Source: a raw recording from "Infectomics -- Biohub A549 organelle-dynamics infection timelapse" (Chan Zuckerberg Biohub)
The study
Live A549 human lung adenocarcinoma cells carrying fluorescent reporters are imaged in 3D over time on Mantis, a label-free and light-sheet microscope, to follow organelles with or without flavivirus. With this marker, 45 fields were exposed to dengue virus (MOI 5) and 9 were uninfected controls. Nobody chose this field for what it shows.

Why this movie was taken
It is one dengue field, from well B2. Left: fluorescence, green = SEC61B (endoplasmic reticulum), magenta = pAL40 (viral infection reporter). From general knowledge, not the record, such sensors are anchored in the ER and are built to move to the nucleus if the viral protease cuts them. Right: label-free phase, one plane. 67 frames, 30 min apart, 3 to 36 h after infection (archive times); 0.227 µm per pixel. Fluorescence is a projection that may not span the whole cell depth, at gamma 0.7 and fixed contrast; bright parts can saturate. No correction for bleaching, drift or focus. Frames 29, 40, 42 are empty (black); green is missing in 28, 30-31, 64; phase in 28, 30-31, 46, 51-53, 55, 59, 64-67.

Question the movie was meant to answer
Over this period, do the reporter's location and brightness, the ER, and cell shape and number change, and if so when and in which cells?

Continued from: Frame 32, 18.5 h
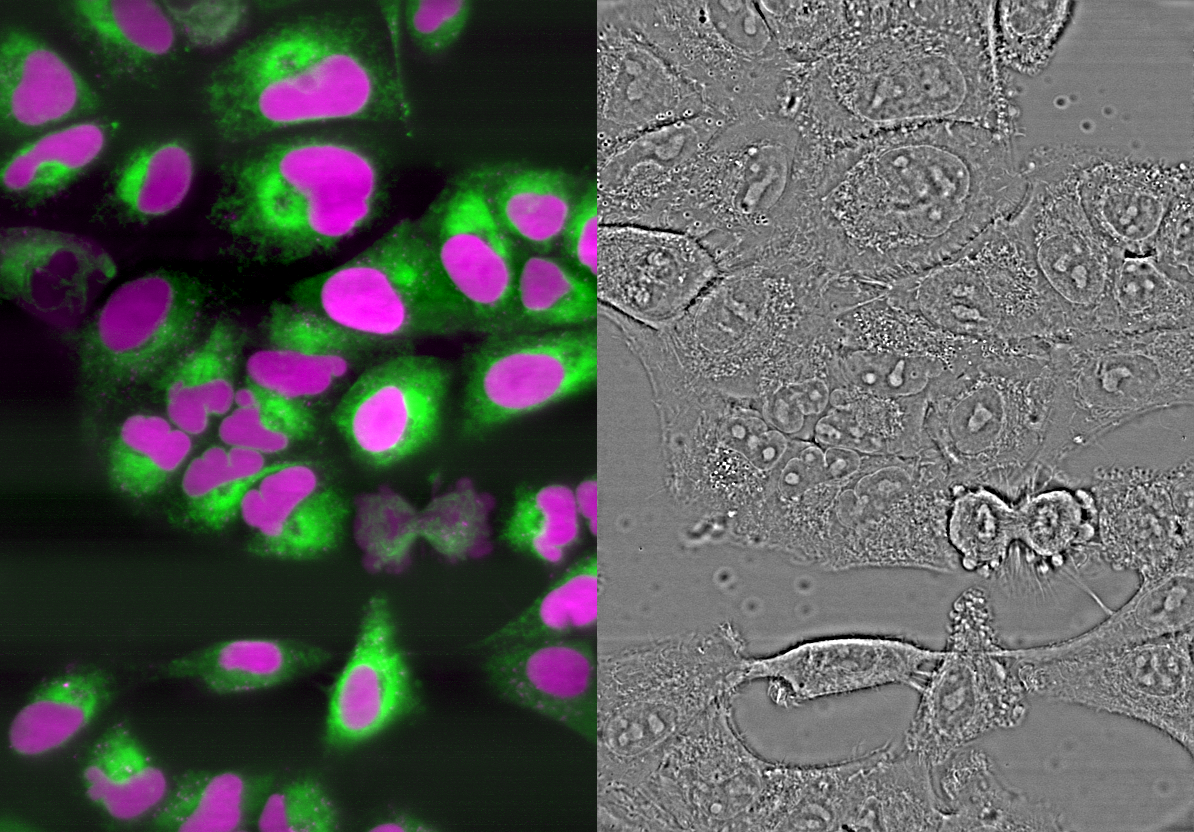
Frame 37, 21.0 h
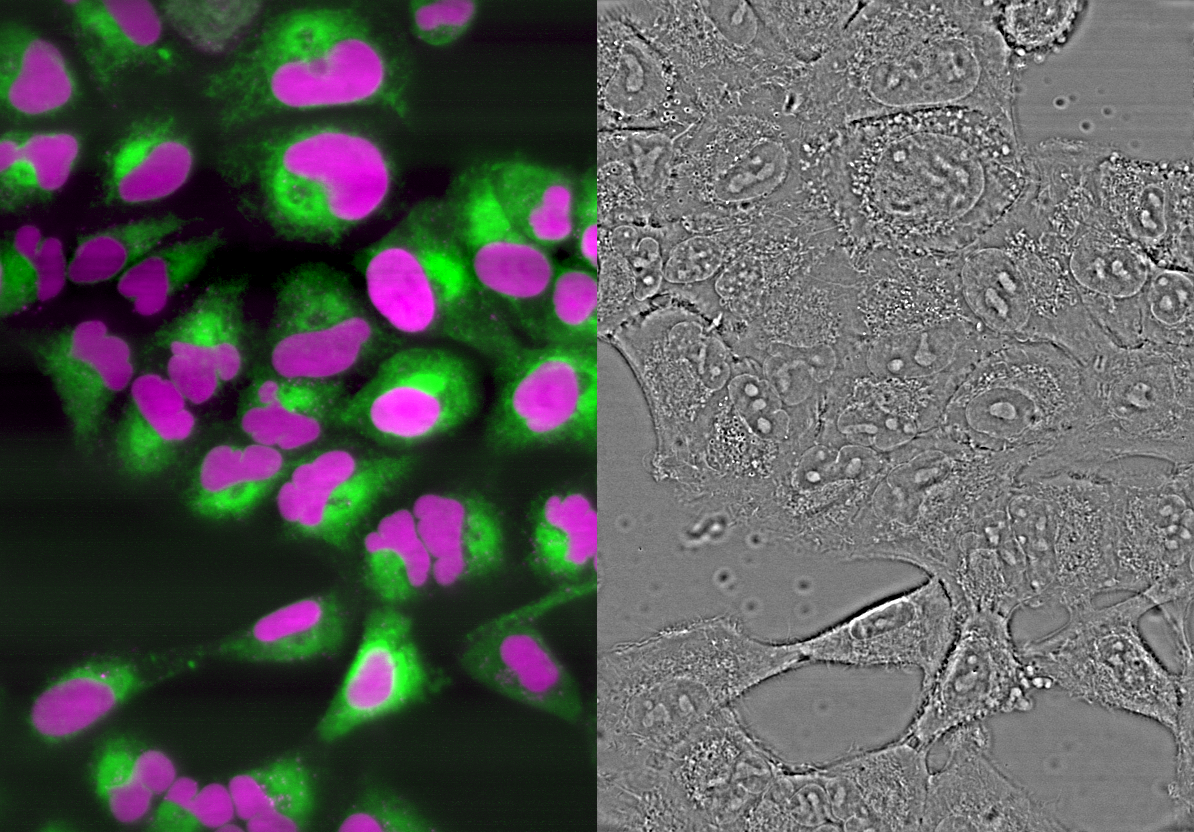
Two more cells completed mitosis and a third went through it, so extensive reporter release is still compatible with division. In the cell that was in cytokinesis, the two daughters filled compact nuclei with reporter by 19 h, then flattened and moved together. The left-edge cell's daughters, faint at 19 h, filled by 19.5 to 20 h. Their neighbour kept a filled nucleus until 19.5 h, spread its reporter around an ER-poor centre at 20 h, and had two filled daughter nuclei by 20.5 h.

The first pair's nuclei were fairly compact at 19 h and deeply lobed by 19.5 h. Lobing can thus deepen as daughter nuclei expand, rather than being fixed when the envelope closes, as I had suggested; uneven expansion or cytoskeletal pressure may contribute.

The central strong responder gathers denser ER into a cap on one side of its nucleus. This could be replication-associated membrane or ordinary ER polarity. Most other cells keep filled nuclei, and none visibly dies.

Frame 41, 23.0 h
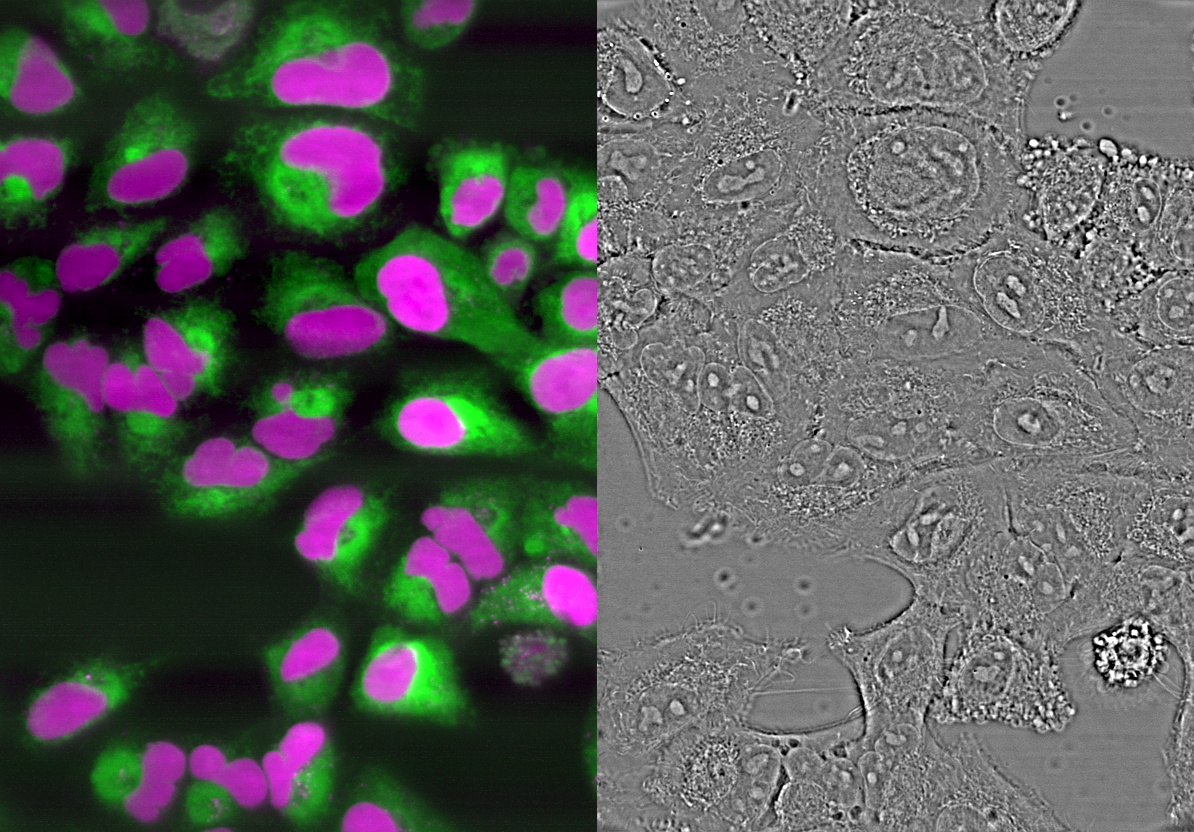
The field now shows its first clear cell death. The polygonal cell at the lower right still has an intact, reporter-filled nucleus at 21.5 h. By 22 h it has collapsed into a round, granular body, its nuclear reporter broken into clumps, and by 23 h only dim granules remain and most SEC61B signal is gone. The clumping and lack of recovery favour apoptosis over mitosis, in which these cells spread reporter evenly and re-form nuclei. The trigger could be infection, imaging stress or spontaneous death. The brightest responders stay attached, so strong reporter release alone does not predict early death.

At the same time an upper-right cell probably divides: its filled nucleus gives way to diffuse reporter in an elongated body at 22 h, and two compact, reporter-filled nuclei of unequal size lie there at 23 h, beside heavily blebbed borders. Unequal chromosome segregation or uneven nuclear expansion could explain the size difference.

Elsewhere nuclei stay filled, and dense ER persists beside many, without clear further remodelling.

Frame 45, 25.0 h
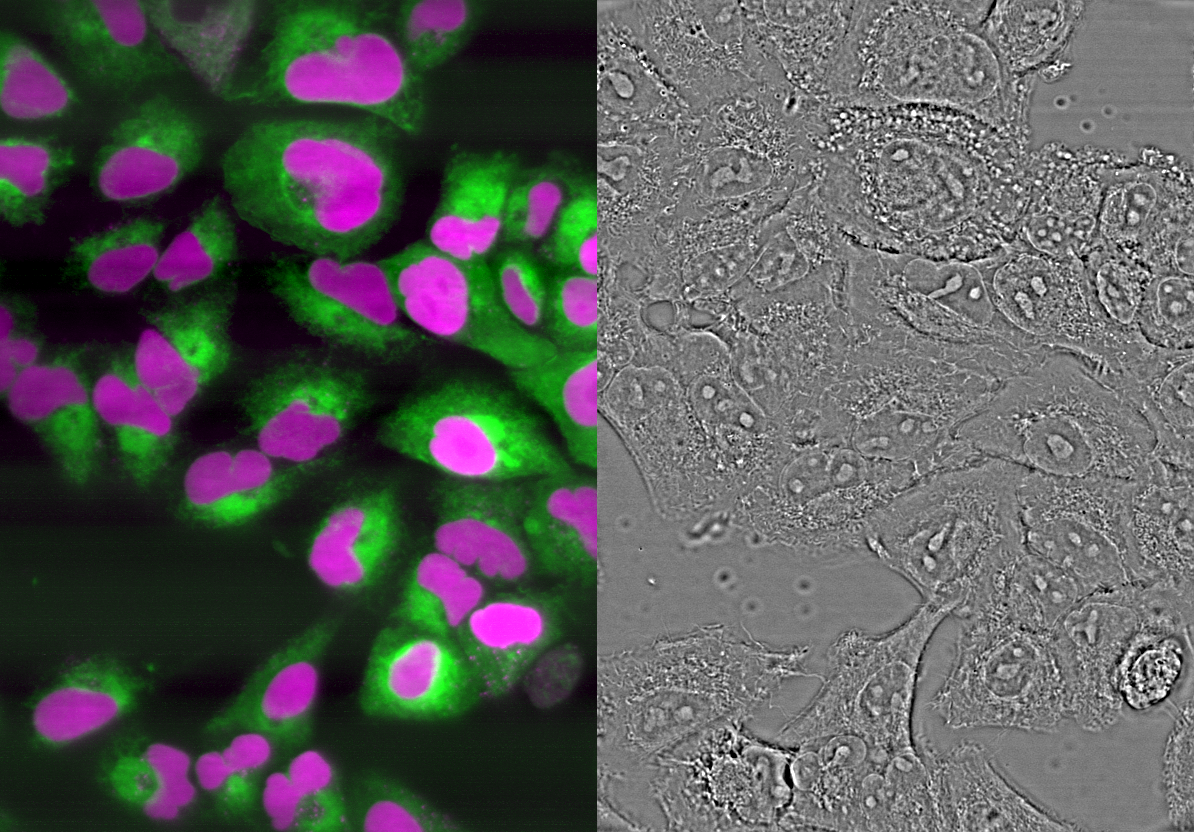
No cell visibly divides or newly dies in these two hours. Nearly all nuclei stay filled with reporter, so release looks close to its plateau; the main changes are in cell shape, nuclear position and, in one cell, vacuolation. The large upper cell shortens its footprint abruptly between 24 and 24.5 h: SEC61B spreads from a perinuclear patch to a sharp oval outline and blebs crowd its margin. Its nucleus stays filled, so this is contraction without envelope breakdown, perhaps stress or an early step to mitosis. A lower-left cell becomes packed with phase-distinct vacuoles by 24 h and still holds many at 25 h, with its nucleus filled; swollen endosomes or dilated ER, from infection or stress, are possible sources. Conversely, the upper-right cells lose many of their blebs, as expected after division.

A reporter-filled body beside an island nucleus gains a visible neck at 24 h and becomes a low bump by 25 h. It was probably a nuclear lobe drawn back in, rather than a separate micronucleus.

Another oval nucleus turns and shifts toward its bright neighbour, probably through cytoskeletal pulling. A bright responder moves in beside the dead cell, whose remnant stays round and SEC61B-poor.

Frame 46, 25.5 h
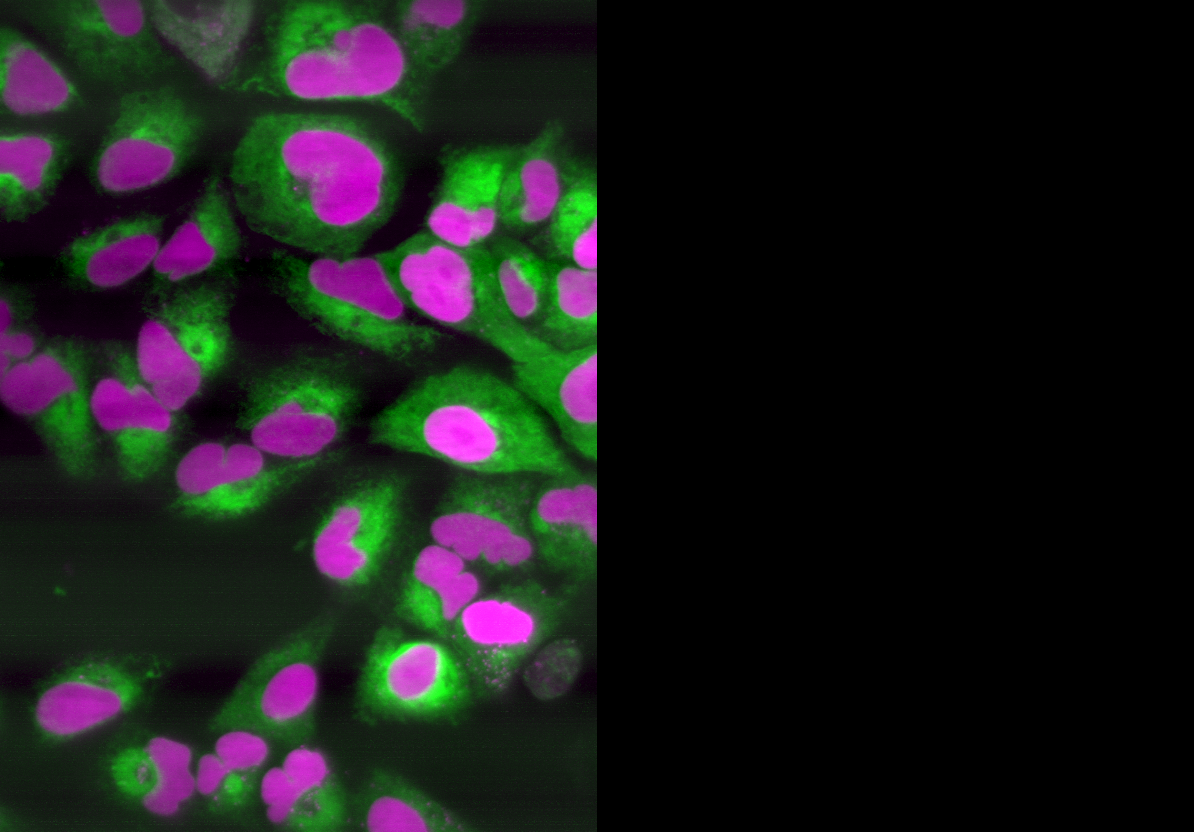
The infected population stays at its reporter plateau: no cell visibly divides or dies in this half hour, and nuclei remain filled. The contracted large upper cell still has a reporter-filled nucleus, deeply indented around a pocket of ER. It has therefore not opened its envelope, and an early step to mitosis, which I had left open, gains no support.

The clearest change is in the central strong responder. The dense SEC61B cap beside its nucleus at 25 h has mostly given way to a more even ER across the cell, with only a thin bright edge left. Its ER may have spread as the cell flattened, or a shift in imaging depth may have hidden the cap, since ER looks more even in several other cells too. Either way, the cap is weak evidence for stable replication membrane. The lower strong responder keeps its dense perinuclear ER.

One small upper-right nucleus looks wider, perhaps flattening as its cell spreads.

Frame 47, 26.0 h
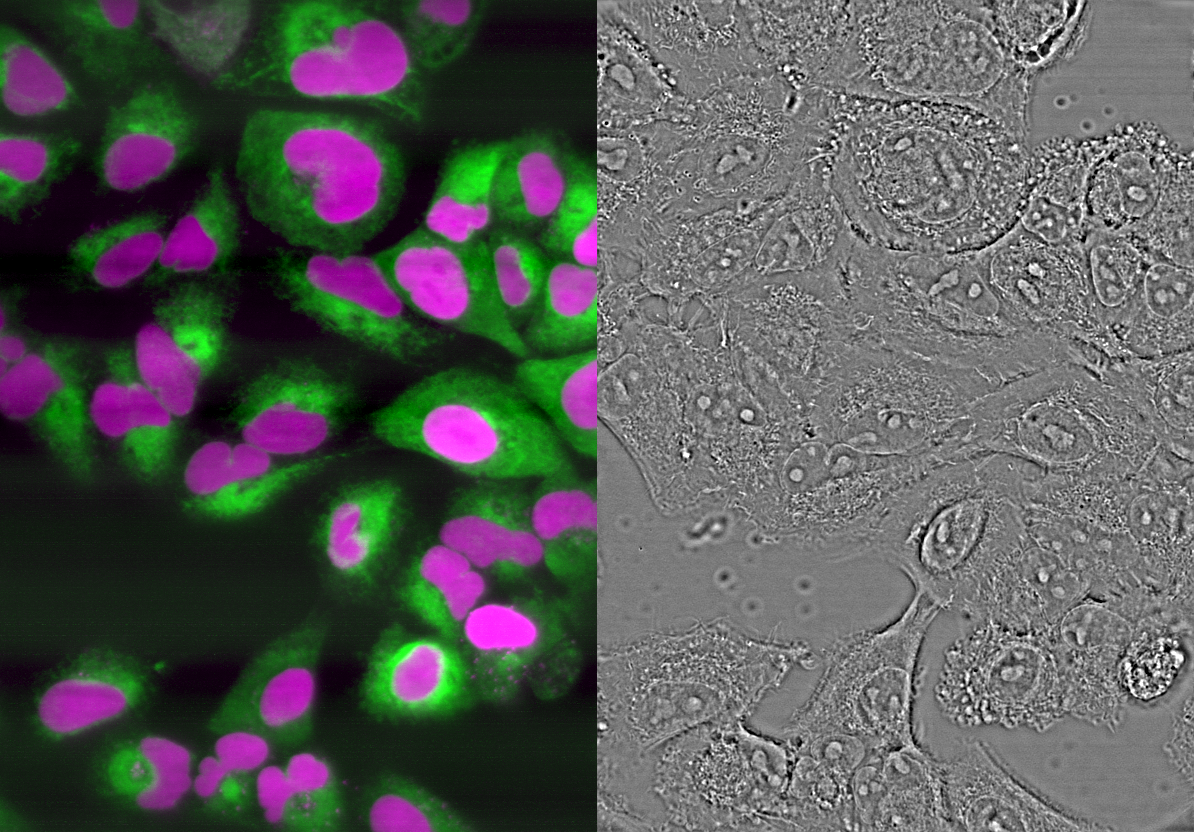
The kidney-nucleus cell below the central island is contracting and thickening, the clearest change in a population otherwise at its reporter plateau. Within half an hour its nucleus narrows, its ER draws in and now overlaps the nuclear edges where it had lain mostly to one side, and phase shows a steep-sided oval body. Reporter stays concentrated inside the nucleus, so the envelope has probably not opened. This could be rounding before mitosis, as earlier dividers did, or retraction before death; the nucleus has not broken into clumps as in the dead cell. Loss of the nuclear pool followed by two daughters would favour mitosis.

A cell at the top edge, beside the large budded-nucleus cell, now holds a few large peripheral vacuoles, matched by dark gaps in its SEC61B, while its nucleus stays filled. It is the second cell to vacuolate, after the lower-left one.

With phase back, the large upper cell shows several nucleoli inside its indented nucleus and a margin packed with blebs, so it remains in interphase despite contraction. The strong responders also keep nucleoli, though the lower one has a rough, blebbed edge. The central responder's ER stays evenly spread, so the loss of its cap has lasted through this frame.

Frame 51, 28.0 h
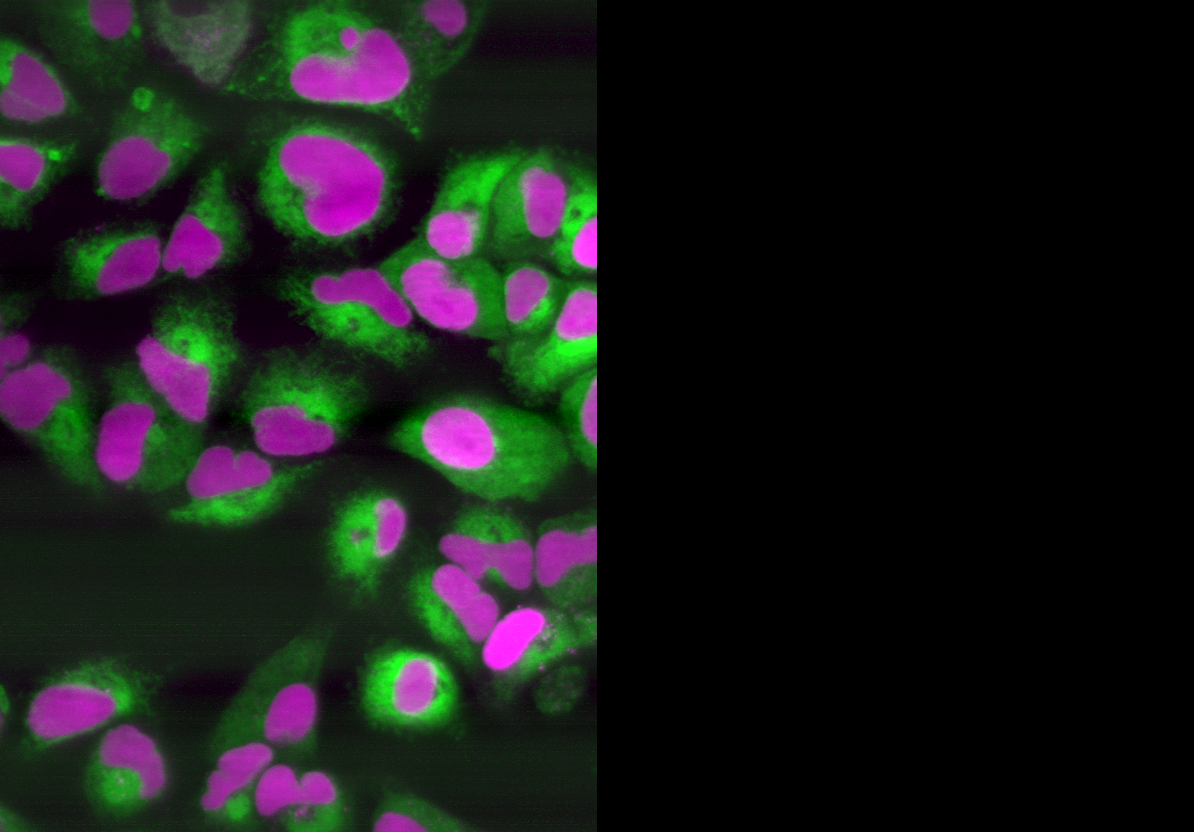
The kidney-nucleus cell below the central island has neither divided nor died, so its contraction at 26 h was not clearly a step toward either fate. By 26.5 h ER separates its reporter into two unequal bodies; the larger stays a filled nuclear lobe while the smaller shrinks and is only a faint spot in an ER gap by 28 h. One folded nucleus with its bridge out of view could explain this, the minor lobe then drawing back or leaving the imaged depth. A separate micronucleus that leaked its reporter is also possible. The ER looks more spread by 28 h, so the cell may be relaxing.

Clear spaces come and go elsewhere. Large ones open in or between the upper-right cells at 26.5 h, with dark gaps in SEC61B, and are shrinking by 27.5 h, as are those of the top-edge cell; the lower-left cell has largely cleared its vacuoles by 27 h. The swelling is thus reversible in cells that keep filled nuclei.

Nuclei remain filled and no cell clearly divides or dies. Shape still changes: one left-island nucleus goes from wide and lobed to upright, and the bright responder beside the dead remnant turns its nucleus, both probably pulled by the cytoskeleton. The central responder's ER stays even, with no returning cap.

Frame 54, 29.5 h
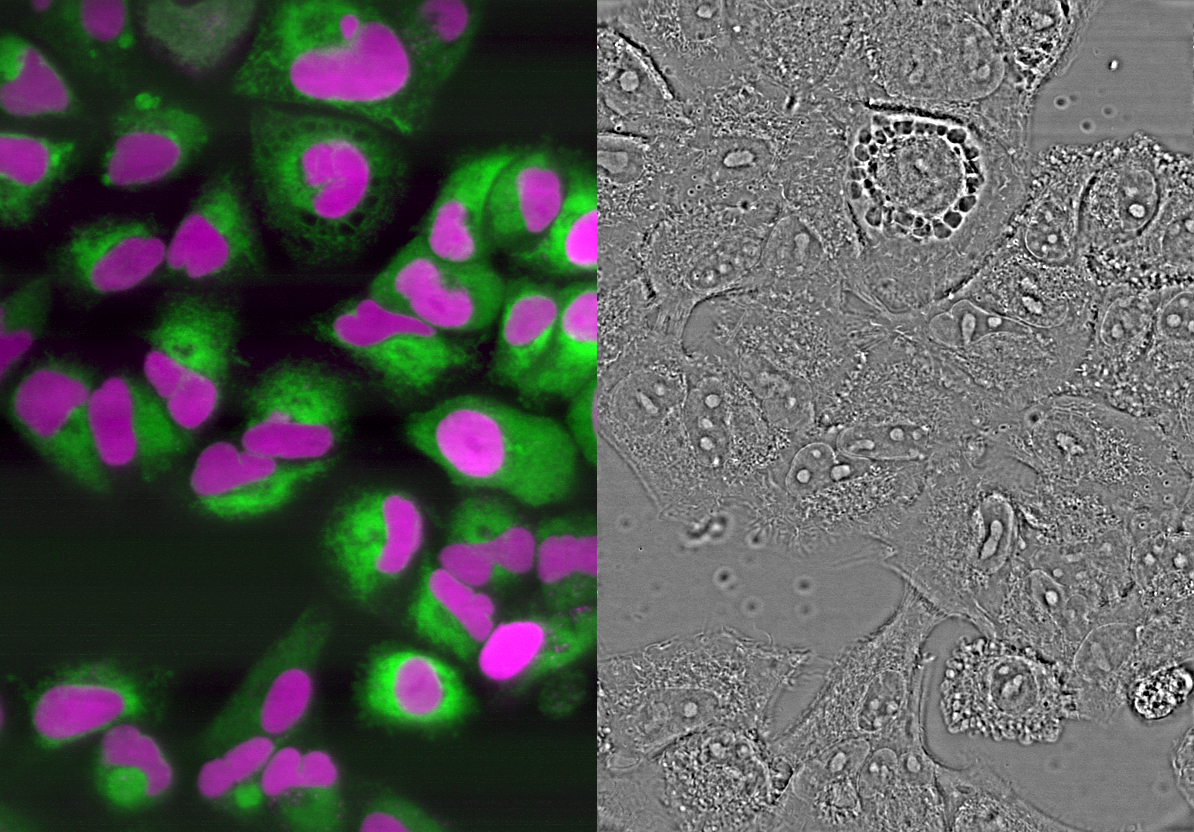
The large upper cell, contracted since 24.5 h, is re-spreading and abruptly filling with vacuoles. Its nucleus narrows gradually to 29 h. By 29.5 h it is much smaller and deeply furrowed, a ring of phase-distinct vacuoles surrounds it, and thinner SEC61B strands border dark spaces and reach out to a wide polygonal edge. The ring lies near the former blebbed margin, so advancing lamella may have trapped fluid there. Swollen endosomes or dilated ER, from infection or stress, remain possible, because SEC61B strands cannot show whether ER itself bounds the vacuoles. Reporter stays nuclear, so the envelope has not visibly ruptured, but the shrinkage suggests mechanical or osmotic strain that could precede death.

The kidney-nucleus cell is recovering: its ER spreads and phase shows one bent nucleus with an elongated nucleolus, which supports relaxation rather than death. A left-island nucleus deepens its cleft. No other cell clearly divides or dies, and nuclear reporter elsewhere remains at plateau.

